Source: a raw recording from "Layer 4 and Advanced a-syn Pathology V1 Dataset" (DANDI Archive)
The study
Alpha-synuclein preformed fibrils, which seed Lewy-like aggregates, were injected into mouse primary visual cortex (V1), and neuronal calcium was imaged there in vivo months later. One arm follows layer 4 in Scnn1a-Cre:GCaMP8s mice at 3-6 months; another uses Thy1-jRGECO1a mice at a later stage.

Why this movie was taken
It is one of many routine recordings, not chosen for what it shows. It is a spontaneous activity run in live mouse 1085, 4 months after injection; the file does not say whether this mouse got fibrils or was a control. Two-photon imaging of GCaMP8s, mainly in layer 4 excitatory neurons; it brightens when they fire and does not label aggregates. Left: fluorescence, fixed contrast. Right: same field, dF/F against each pixel's 30th percentile in this clip, black 0% to white +107%; fine speckle is noise, embossed edges are tissue motion. Excerpt of raw frames 1353-1952 of 3000 at 10 Hz, 4 averaged per frame (0.4 s), 150 frames, 0-59.6 s. Rigidly aligned and smoothed; no bleaching correction stated. Scale not recorded; the picture may be rotated or mirrored. No stimulus is stated.

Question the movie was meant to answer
Which cells in this field, if any, change in calcium signal during a spontaneous run, when, and are any changes isolated or shared?

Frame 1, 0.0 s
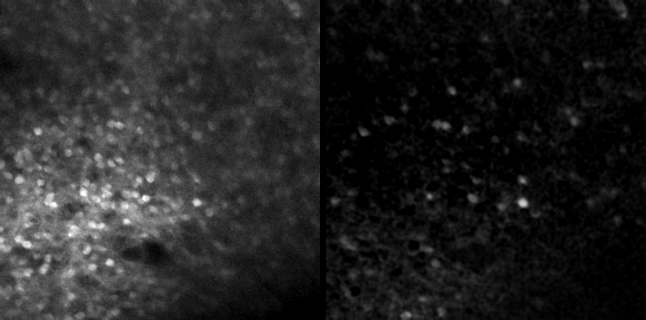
Excitatory neurons in layer 4 of mouse V1 are at work here without a stated stimulus. These cells normally receive thalamic input and excite one another and layer 2/3, while local inhibition keeps firing sparse. When a neuron spikes, calcium enters through voltage-gated channels and binds GCaMP8s, which brightens quickly and then fades as calcium is pumped out. The run asks whether such events occur singly or together. In the wider study, seeded alpha-synuclein might alter this balance, but this animal's treatment is unknown and the sensor cannot show aggregates.

Small, round, tightly packed somata crowd one side of the field, as expected for layer 4, within glowing neuropil of dendrites and axons. The dark gap beside them is probably a blood vessel. Labelling thins away from this cluster, perhaps because the imaging plane leaves layer 4, or because expression or light delivery falls off.

The network is now in a sparsely active state: a scattering of somata sit above their own baselines, strongest in one at the cluster's edge, while most bright cells stay near theirs. Resting fluorescence therefore does not mark activity. Faintly raised neuropil surrounds dark, unresponsive somata deep in the cluster, hinting at weak shared input. Because the clip starts mid-recording, some signals may be decaying from earlier firing.

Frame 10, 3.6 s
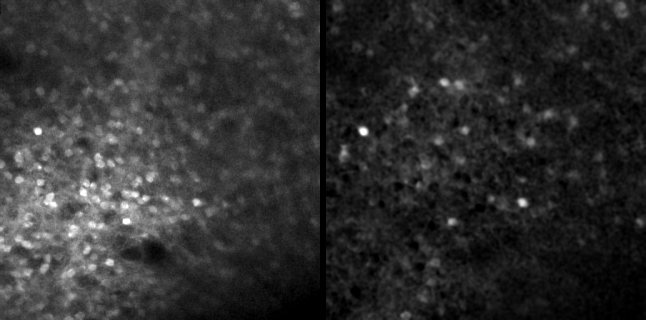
Individual layer 4 neurons fire at different times, so the strongest activity is still mostly isolated. A soma on the cluster's upper margin, only faintly active at first, brightens sharply by 1.2 s and stays high to 3.6 s. The neuron that was strongest at the start stays elevated too, peaking near 1.6 s and dimming slightly by the end. GCaMP8s usually decays within about a second after a few spikes, so both cells are probably firing repeatedly. That also makes leftover signal from earlier firing a poor explanation for the starting neuron.

A third neuron, near the presumed vessel, lights up at 3.2 s and is already fading by 3.6 s, which suggests a brief burst. Its immediate neighbours do not join it, but a mid-cluster soma and one at the cluster's far edge rise and fade with the same timing. That coincidence could be chance or a shared input that selects scattered cells.

At 3.6 s the neuropil rises weakly across much of the field around darker somata, while a few upper cells strengthen. This may be shared synaptic input too weak to fire most cells, but one frame cannot exclude a small focus shift.

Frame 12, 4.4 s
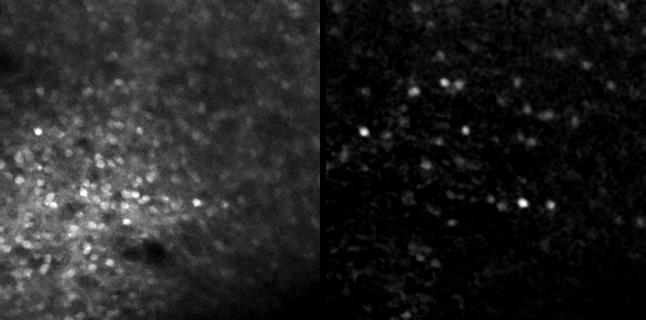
The shared, weak activation ends while a few neurons keep firing, so the diffuse signal and the strong somatic signals come apart. The neuropil rise seen at 3.6 s falls through 4.0 s and is nearly gone by 4.4 s. That speed fits GCaMP8s decay after a brief volley in many axons and dendrites. However, faint streaked edges across the cluster at 4.4 s suggest slight tissue movement, so part of the drop may not be neural.

Against this falling background, two neurons switch on more strongly at 4.0 s: one in the upper cluster, and one just beyond the persistently active edge neuron, which brightens further by 4.4 s. Another upper-margin cell also strengthens. Their rises cannot be spillover from fading neuropil, so they probably reflect new spikes, perhaps triggered by the volley or merely coinciding with it. The neuron near the presumed vessel keeps fading, as expected after a single burst.

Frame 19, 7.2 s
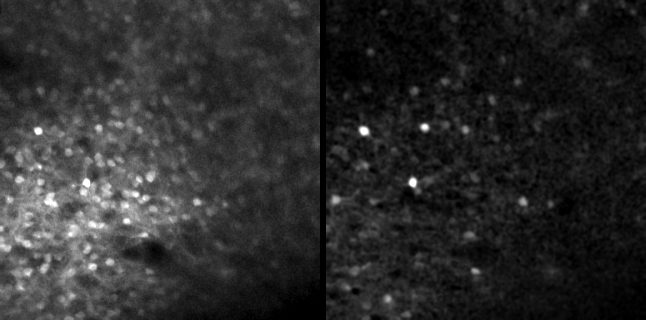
Active firing passes from one set of layer 4 neurons to another, with little sign of simultaneous recruitment. The long-active edge neuron peaks around 5.2-5.6 s, then fades along with its outer neighbour and the upper-margin cells. A cell below the presumed vessel comes on at 4.8 s and declines after 5.6 s. By 6.4 s a mid-cluster neuron, barely active at 5.6 s, is the strongest in the field and remains so through 7.2 s. Short processes beside its soma light up too, probably dendrites filled with calcium by back-propagating spikes during a strong burst. An upper-cluster neuron also appears by 6.4 s and strengthens, while the soma on the opposite upper flank stays bright throughout.

The neuropil rises again at 4.8 s about as strongly as at 3.6 s, falls to its usual level by 5.6-6.0 s and returns fully at 7.2 s, so weak shared activation recurs rather than ending at 4.4 s. Recurring synaptic input would do this at GCaMP8s speed; small tissue movement may add to it, but would not explain the separately timed somatic bursts.

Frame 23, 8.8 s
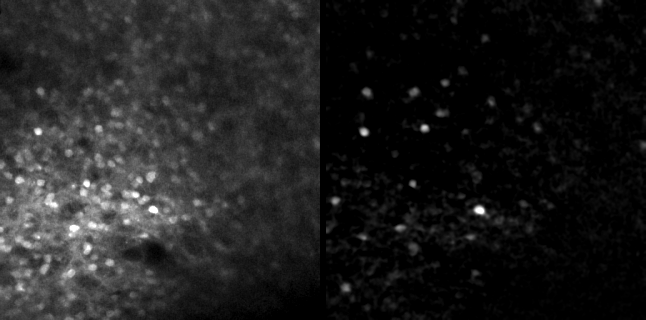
Layer 4 activity now becomes partly shared: at 8.0 s a loose set of neurons brightens modestly together, including several at the upper margin, an adjacent pair in mid-cluster and cells nearer the presumed vessel. Cells between them stay dark and the upper neuropil falls, so this probably reflects selective recruitment by common input, although a slight focus shift could add to it. Most of the set dims by 8.8 s. This tempers my earlier view that there was little simultaneous recruitment.

One member goes further: a neuron on the cluster's flank above the vessel, weak at 8.0 s, becomes the strongest by 8.4 s and stays so at 8.8 s, suggesting a sustained burst. Another, deeper in the cluster, shows a thin process at 8.4 s, probably a dendrite or axon carrying calcium. A neuron at the vessel's upper edge peaks alone at 7.6 s.

The earlier mid-cluster burster fades steadily over 1.6 s, its processes first, probably as firing tapers and calcium clears faster from thin branches than from the soma.

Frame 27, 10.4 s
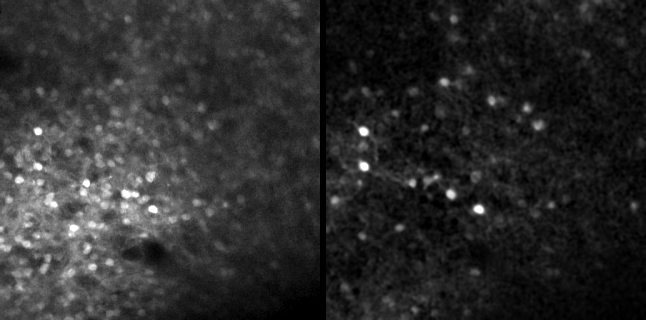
Layer 4 moves into a more strongly active state by staggered recruitment: as one group winds down, another builds. The flank neuron above the vessel keeps its high calcium throughout, about 2 s in all, so it is probably still spiking. A close neighbour joins at 9.6 s and strengthens. A soma on the cluster's opposite side, faint at 9.6 s, is strong by 10.0 s, and the modestly active cell above it jumps at 10.4 s. These onsets, 0.4 s apart, could reflect recurrent excitation or a shared drive reaching cells with different thresholds; their order does not prove a chain.

The two opposite-side neurons show thin processes at 10.4 s, probably dendrites or axons carrying spike-evoked calcium. One runs toward an active soma, but that does not establish a synapse.

Several cells beyond the upper flank also strengthen, while other upper-margin cells fade, arguing for selective recruitment. Neuropil rises from 10.0 s, though embossed edges then show tissue motion, so that part is uncertain.

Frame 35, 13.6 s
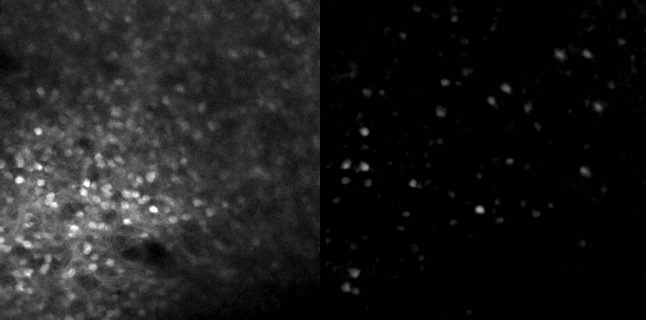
Layer 4's strong bursts wind down slowly while activity spreads over more cells, including neurons well outside the dense cluster; the number of active somata is highest near 12.4 s. The flank neuron above the vessel weakens to 12.0 s, partly recovers at 12.4-12.8 s and is still the strongest at 13.6 s. Its neighbour drops by 11.6 s and only partly recovers at 12.4 s. The opposite-side pair dims over about 3 s, slower than GCaMP8s decay alone, so firing probably tapers rather than stops. The highly active state therefore lasted about 3 s.

Recruitment continues: the neuron near the vessel that burst at 3.2 s fires again briefly around 11.2-11.6 s, and the same mid-cluster soma joins it. A soma beside the lower member of the opposite-side pair builds from 11.6 s, peaks at 12.4 s, then fades. Several neurons in the sparse region brighten modestly from 11.6-12.0 s and persist, perhaps through shared drive.

At 13.6 s the background falls abruptly everywhere, even where labelling is sparse. Cell outlines do not change, so focus is an unlikely cause, and the proportional loss is larger in neuropil (about 17%) than in resting somata (about 12%). A synchronous neuropil pause fits, though a brightness change is not excluded; either would exaggerate the somatic dimming.

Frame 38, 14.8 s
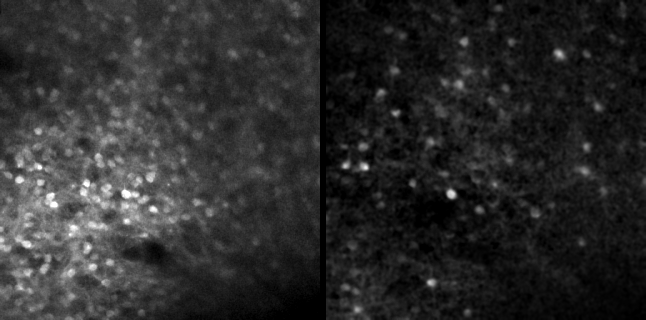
Layer 4 passes through a brief quiet phase, then re-engages with a mixture of returning and new neurons. The low background lasts through 14.0 s while surviving somatic signals keep dimming. Neuropil starts to return at 14.4 s and strengthens by 14.8 s. New somatic activity comes with it: a mid-cluster neuron, silent at 14.4 s, is the strongest cell by 14.8 s. It is the flank neuron's neighbour that burst near 10 s, so the same cell is recruited again. An isolated soma below it, several cells at the upper margin and one in the sparse region also brighten. A rise that fast in single cells indicates fresh spiking, probably driven by renewed shared input.

Two neighbours at the cluster's far edge, which had faded only partly, brighten again, while the flank neuron above the vessel keeps declining, so recruitment remains selective. A pause in shared input followed by its return would explain why neuropil and somata recover together. The background also rises where labelling is sparse, which coherent neuropil could do, but a brightness change may still contribute.

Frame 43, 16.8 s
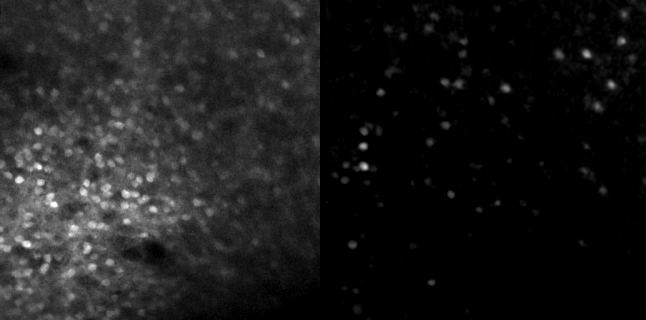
Layer 4 activity becomes locally grouped, then shifts toward neurons outside the dense cluster. The mid-cluster neuron holds high calcium through 15.6 s, then fades, as expected when a burst ends. The isolated soma below it peaks at 15.2 s and drops sooner. At 15.6 s the far-edge group strengthens together with an upper-margin pair and a neuron farther along that margin. Haze surrounds the far-edge group through 16.0 s while neuropil deeper in the cluster darkens; this patchiness suggests local synaptic input or recurrent excitation, though out-of-focus somatic light could contribute.

As these signals fade, several neighbours in the sparse region build from 16.0 s and are bright by 16.4 s. They probably share a later input, but the lag does not prove that activity spread to them.

At 16.8 s the background drops about 12% almost everywhere within 0.4 s while many somata stay above baseline. Cell outlines stay the same, so a focus shift is unlikely. Neuropil signals can be coherent over at least 200 µm in mouse V1 (PMC5519560), so a pause reaching poorly labelled tissue is plausible; a brightness change remains possible.

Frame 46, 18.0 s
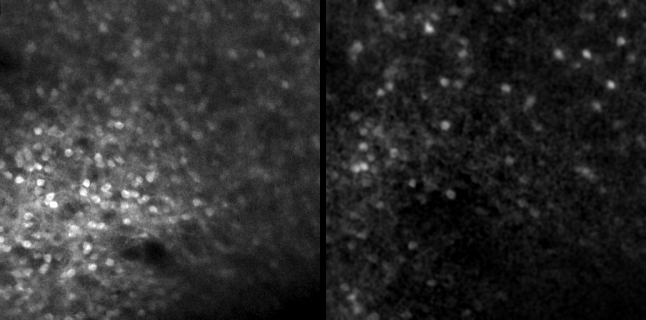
Layer 4 regains weak, regional background activity while the last wave of firing winds down and a few new neurons join. The neuropil signal returns within 0.4 s, at 17.2 s, and by 18.0 s is strongest around the far-edge group and upper margin, but stays low in well-labelled tissue above the presumed vessel. A uniform brightness change would not spare that tissue, so regional synaptic input probably contributes, though uneven focus could too.

Two far-edge neurons hold high calcium through 17.2 s and then dim; a cell touching the lower one brightens only at 18.0 s. The sparse-region neurons fade only modestly over more than a second, which suggests continued spiking. Meanwhile a mid-cluster soma emerges by 17.6 s and holds, an upper-cluster neuron climbs gradually, and two cells well beyond the upper margin strengthen through 18.0 s. These staggered onsets fit selective recruitment by weak shared drive, perhaps limited by inhibition, rather than a synchronous network burst.

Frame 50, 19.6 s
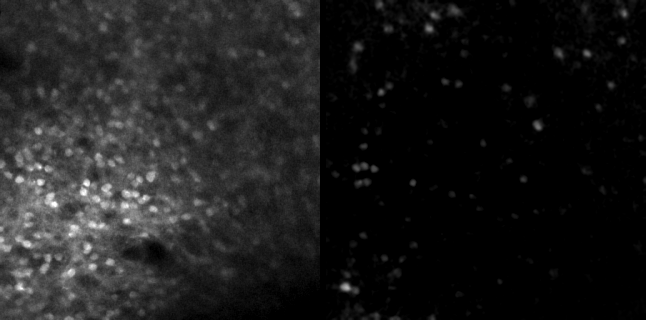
Layer 4 keeps local groups firing while its weak background signal shifts and then drops out. In the far-edge group the two earlier neurons go on fading, but the cell touching the lower one, which joined at 18.0 s, is brighter still at 18.4 s before it dims. Another neighbour strengthens by 19.2 s, and a pair just below emerges at 18.8-19.2 s. Adjacent somata joining over less than a second suggests shared local input or recurrent excitation, though spillover of light between touching cells may exaggerate it.

Elsewhere, a neuron at the cluster's far corner jumps at 18.8 s and stays strong, probably by repeated spiking, as neuropil brightens sharply around it and below the presumed vessel up to 19.2 s. A sparse-region neuron comes on at 18.0 s, is strongest at 19.2 s and outlasts the background, while the upper-cluster neuron fades out by 19.2 s.

At 19.6 s the background drops about 17% nearly everywhere within 0.4 s, the third such drop since 13.6 s. Somata survive it, cell outlines are unchanged, and resting somata lose proportionally less than neuropil. That favours a shared pause in neuropil activity over a focus shift, without excluding a brightness change.

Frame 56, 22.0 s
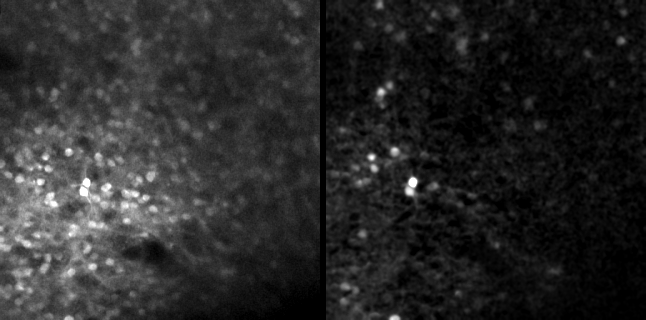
Layer 4 concentrates its strongest firing in one mid-cluster neuron, whose touching neighbour then joins. The first soma, the same cell that burst at 6.4 s, climbs from weak at 19.6 s to very strong by 21.2 s and stays there. Such build-up over several GCaMP8s decay times points to repeated spiking rather than one event. Its neighbour stays dim until 21.2 s, then rises to 22.0 s; that lag argues against light spillover alone and fits shared input or recurrent excitation. Thin processes at the pair by 22.0 s are probably calcium-filled dendrites.

In the far-edge group, one soma jumps at 20.0 s and its neighbour peaks about 0.4-0.8 s later; both fade slowly while another nearby cell builds from 21.2 s. A pair beyond the upper margin also strengthens by 21.6 s, as the far-corner and sparse-region neurons decline.

The background returns at 20.0 s, dips at 20.4 s and rises again by 20.8 s, so weak shared input, if that is its source, fluctuates irregularly within a second. Embossed edges by 22.0 s indicate tissue motion, so the later neuropil rise is uncertain.

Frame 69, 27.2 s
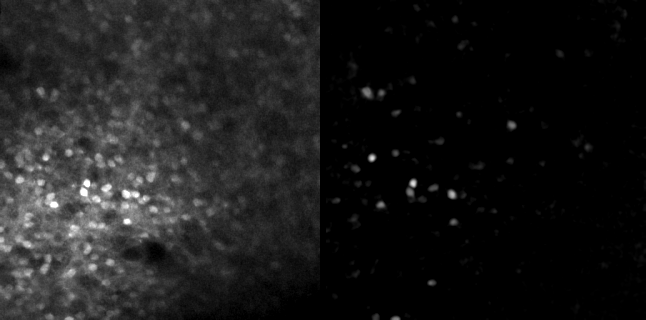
Layer 4 hands activity from the strongly firing mid-cluster pair to a scattered set of neurons. The later-joining member of the pair peaks around 22.4 s and dims first. Its partner stays strong through 26.4 s, then weakens, so touching neurons can be recruited together yet keep separate firing patterns. One far-edge neuron strengthens by 24.0 s and remains high through 26.4 s, probably through continued spiking. A sparse-region neuron rises from 23.2 s, peaks around 24.4 s, dips and recovers by 26.0 s, which suggests two bursts. A soma cut by the field's lower edge is also strongly active on and off throughout.

The neuron above the presumed vessel that fired at 3.2 and 11.6 s, silent at 24.8 s, bursts by 25.6 s and fills thin processes, probably dendrites. These are gone by 26.0 s as the soma fades. A cell below the vessel flashes at 26.4-26.8 s together with a mid-cluster soma that peaks at 26.8 s; these two also fired together near 15 s.

Neuropil rises with this recruitment, consistent with shared drive, but falls by about 14% at 26.8 s and further by 27.2 s nearly everywhere. Cell outlines stay put, so this need not be a focus change; a pause in input or a brightness change could do it.

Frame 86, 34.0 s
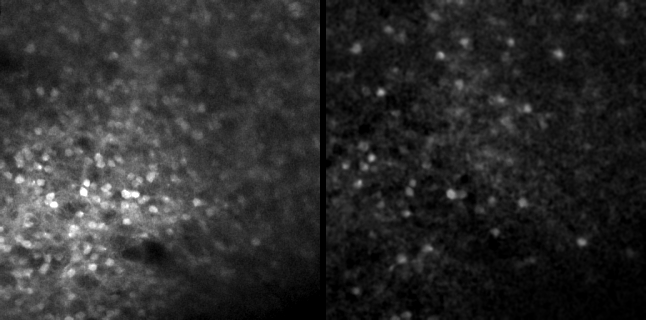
Layer 4 keeps rotating activity through small sets of neurons, and some cells rejoin after pauses. The mid-cluster pair fades from 27.2 to 29.6 s, then its upper member bursts alone by 31.6 s. Its partner is clearer at 32.8 s, and both are weak by 34.0 s. A far-edge neuron likewise lapses and returns, accompanied by a neighbour at 32.8 s. Such repeats probably reflect renewed synaptic drive onto excitable cells, though local recurrent excitation could help.

Other bursts are separate. The soma cut by the field's lower edge is the strongest cell from about 29.2 to 31 s and fades by 32.8 s. Neurons above and below the presumed vessel peak near 29.6 s, another on the cluster's flank brightens at 31.6 s and declines by 32.8 s, and an isolated sparse-region cell is active from 31.6 s and still bright at 34.0 s, suggesting sustained firing.

Neuropil recovers after 27.2 s, fluctuates, and by 34.0 s is raised mainly above and beside the cluster, alongside several weakly active somata. Regional shared input is plausible, but uneven focus is possible. Embossed edges at 30.4 s mark tissue motion, so weak cluster signals then are unreliable.

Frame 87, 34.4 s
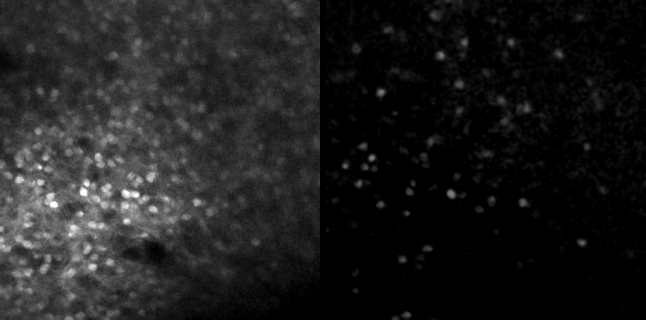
Layer 4's weak background signal drops out while the same scattered neurons stay active, so the 34.0 s firing pattern largely carries over. Neuropil darkens by about 16% within 0.4 s across almost the whole field, including poorly labelled tissue. The cells and the presumed vessel keep their outlines from one frame to the next, so a focus shift is unlikely. Resting somata lose proportionally less than the neuropil around them, which fits a shared pause in synaptic input at GCaMP8s speed, although a brightness change cannot be excluded. Haze lingers in patches above the cluster, as expected if regional input persists there.

Against this darker tissue, a mid-cluster neuron stays the strongest while its touching neighbour weakens. The far-edge group, several cells beyond the upper margin and the isolated sparse-region neuron also persist, probably through continued spiking, although some calcium may simply be decaying. Their modest dimming resembles the background loss, so it does not show that firing tapered. A few faint upper-cluster somata look clearer, probably because the haze around them has gone rather than because of new spikes.

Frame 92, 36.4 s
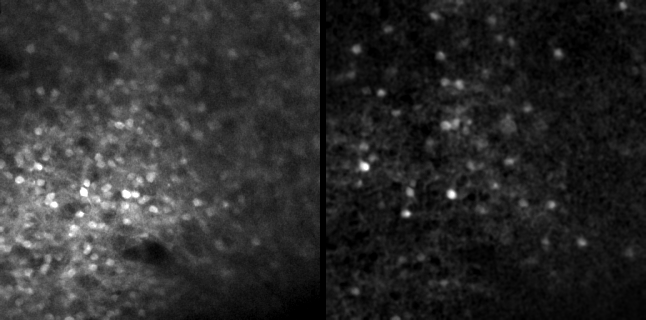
Layer 4 builds firing in a few neurons, and some immediate neighbours join with a lag. The mid-cluster burster strengthens from 34.4 to 36.4 s while its former partner stays quiet, so its calcium is not merely decaying; repeated spiking is likely. A deeper soma emerges at 34.8-35.2 s and holds from 35.6 s. In the far-edge group one neuron climbs to become among the strongest by 36.4 s, as an adjacent member lapses.

In the upper cluster, a neuron appears at 35.2 s and peaks around 35.6 s; its neighbour comes on at 36.0 s and matches it by 36.4 s as the first fades. That relay-like timing could reflect local recurrent excitation or shared input with different thresholds.

Neuropil returns at 34.8 s, dips at 35.6 s and spreads by 36.4 s, with several sparse-region cells brightening. The main bursts persist through the dip, so background change alone cannot explain them, but the modest late brightening is less certain.

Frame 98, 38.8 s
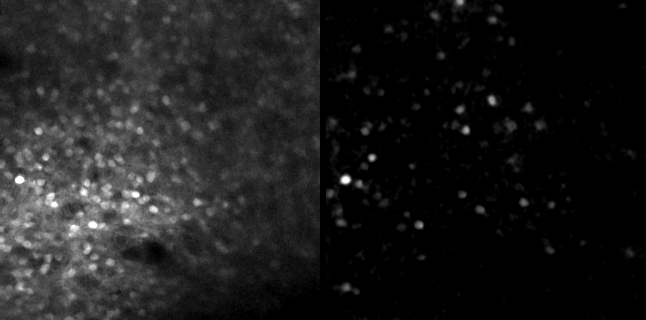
Layer 4's strongest firing moves from the mid-cluster burster to the far-edge group, where neighbouring neurons take turns. The mid-cluster cell loses about 40% of its signal by 36.8 s, lingers at 37.2 s and is near background by 37.6 s, so its spiking probably fell sharply and ended within a second. At the far edge, one soma dims as the adjacent one rises from 36.8 s. Another appears clearly at 37.2 s as a ring, probably calcium in cytoplasm around a dark nucleus, then is among the strongest by 37.6 s and holds to 38.8 s, suggesting sustained firing.

The upper-margin soma that was active early in the clip also returns, peaking at 37.2 s. An upper-cluster neuron peaks around 37.2-37.6 s while a neuron beyond it builds to 38.4 s. A deeper soma jumps alone at 38.4 s.

Neuropil brightens most around the far-edge group as it fires and fades first elsewhere, supporting regional input, though embossed texture in the lower cluster marks motion. At 38.8 s the background drops about 12% nearly everywhere within 0.4 s. Cell outlines hold, so a pause in input or a brightness change fits better than a focus shift; either way the simultaneous somatic dimming is not clear evidence of less firing.

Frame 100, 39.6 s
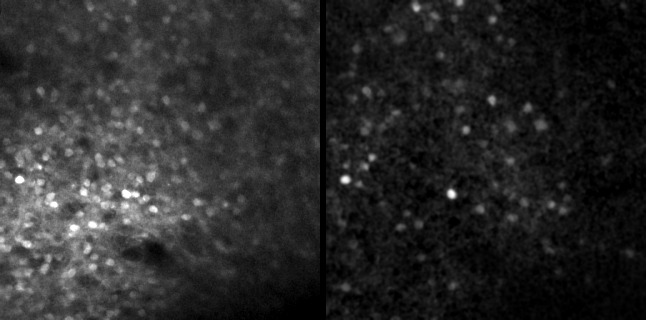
Layer 4 restarts the mid-cluster burster as weak background returns, while the far-edge activity continues. The cell that had fallen silent after 37.2 s is still inconspicuous at 38.8 s, modestly active by 39.2 s and rivals the persistent far-edge soma by 39.6 s, a rise fast enough to need fresh, closely spaced spikes. Its immediate neighbour, weakly active at 38.8 s, fades as this cell rises, so adjacent neurons again keep separate timing. Inhibition or simply different inputs could explain that.

The strongest far-edge neuron stays high through the background's fall and return, supporting continued spiking. A nearby far-edge cell and another deeper in the cluster dim instead, while a neuron beyond the upper margin brightens by 39.6 s.

Background returns first along the flank toward the sparse region at 39.2 s, then almost everywhere. The patchy start fits regional input that then becomes widespread; a brightness recovery alone would not begin in one region, though it could add to the later rise.

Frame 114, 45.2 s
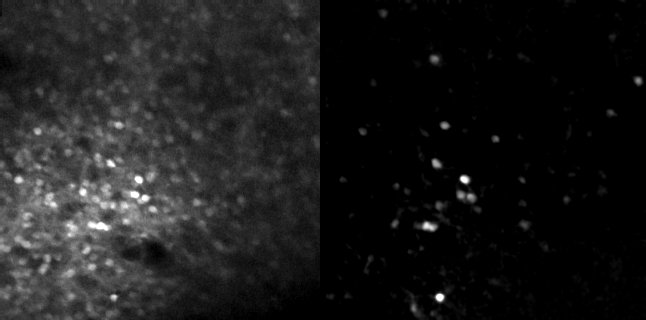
Layer 4 shifts its strongest firing from scattered bursts to a local group above the presumed vessel. The mid-cluster burst is largely gone by 40.4 s, about as fast as GCaMP8s can decay, but the cell returns at 42.4-42.8 s. Upper-margin neurons strengthen at 40.4 s and fade over about 3 s, probably as spiking tapers; the far-edge soma wanes by 43.2 s, before any large background loss.

The lower member of the earlier mid-cluster pair rises at 42.4 s and peaks sharply at 42.8 s. By 44.4-44.8 s a soma near the burster, a touching pair below it and cells beside the vessel brighten together amid neuropil signal. Shared local input or recurrent excitation could recruit them, although clear tissue motion runs from 42.8 to 44.8 s. Two neurons in poorly labelled tissue join from 43.6 s. A lower-edge soma, weak at 43.6-44.0 s, becomes one of the strongest cells at 44.8 s, which points to fresh spiking.

At 45.2 s the background has lost about 20% in 0.8 s, just as the motion subsides. Focus could contribute here, as could a brightness change or a pause in input. The group and the lower-edge soma stay bright despite it, supporting real firing.

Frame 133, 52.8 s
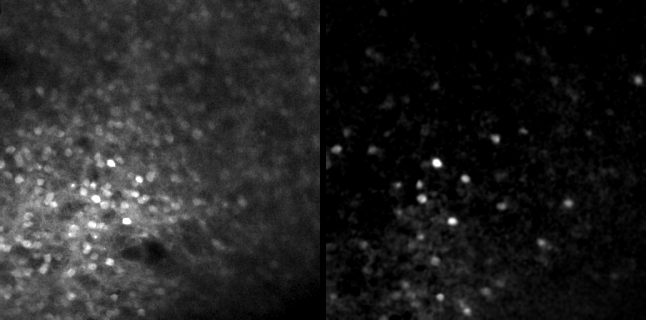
Layer 4 passes through a subdued phase, then recruits a new local set of neurons. The touching pair above the presumed vessel is weak by 46.4 s and the cells beside the vessel wane, although one of them fires again at 48.0 s. The soma near the earlier burster stays the most persistent, dipping at 47.2 s and strong again at 48.0 s, suggesting repeated spiking. Somata and background are lowest together at 47.2 s, the quietest moment so far, while cell outlines stay steady. A shared lull in input or a brightness change could produce this; both recover by 48.0 s.

A mid-cluster neuron, weak at 48.8 s, jumps to very strong at 49.2 s and holds to 52.8 s. By 50.8 s the neuron above the vessel that burst near 3, 11 and 25 s fires again, filling two branching processes, probably dendrites invaded by back-propagating spikes. A mid-cluster soma that joined its earlier bursts joins this one too. By 52.8 s the branches are no longer visible, consistent with faster clearance from thin branches. The partner soma fades between 51.6 and 52.8 s as its own neighbour strengthens, so adjacent cells again keep separate timing.

Neuropil rises mainly in the lower cluster by 51.6 s and lingers. Regional input could drive these bursts, but motion at 50.4 s leaves uneven focus possible.

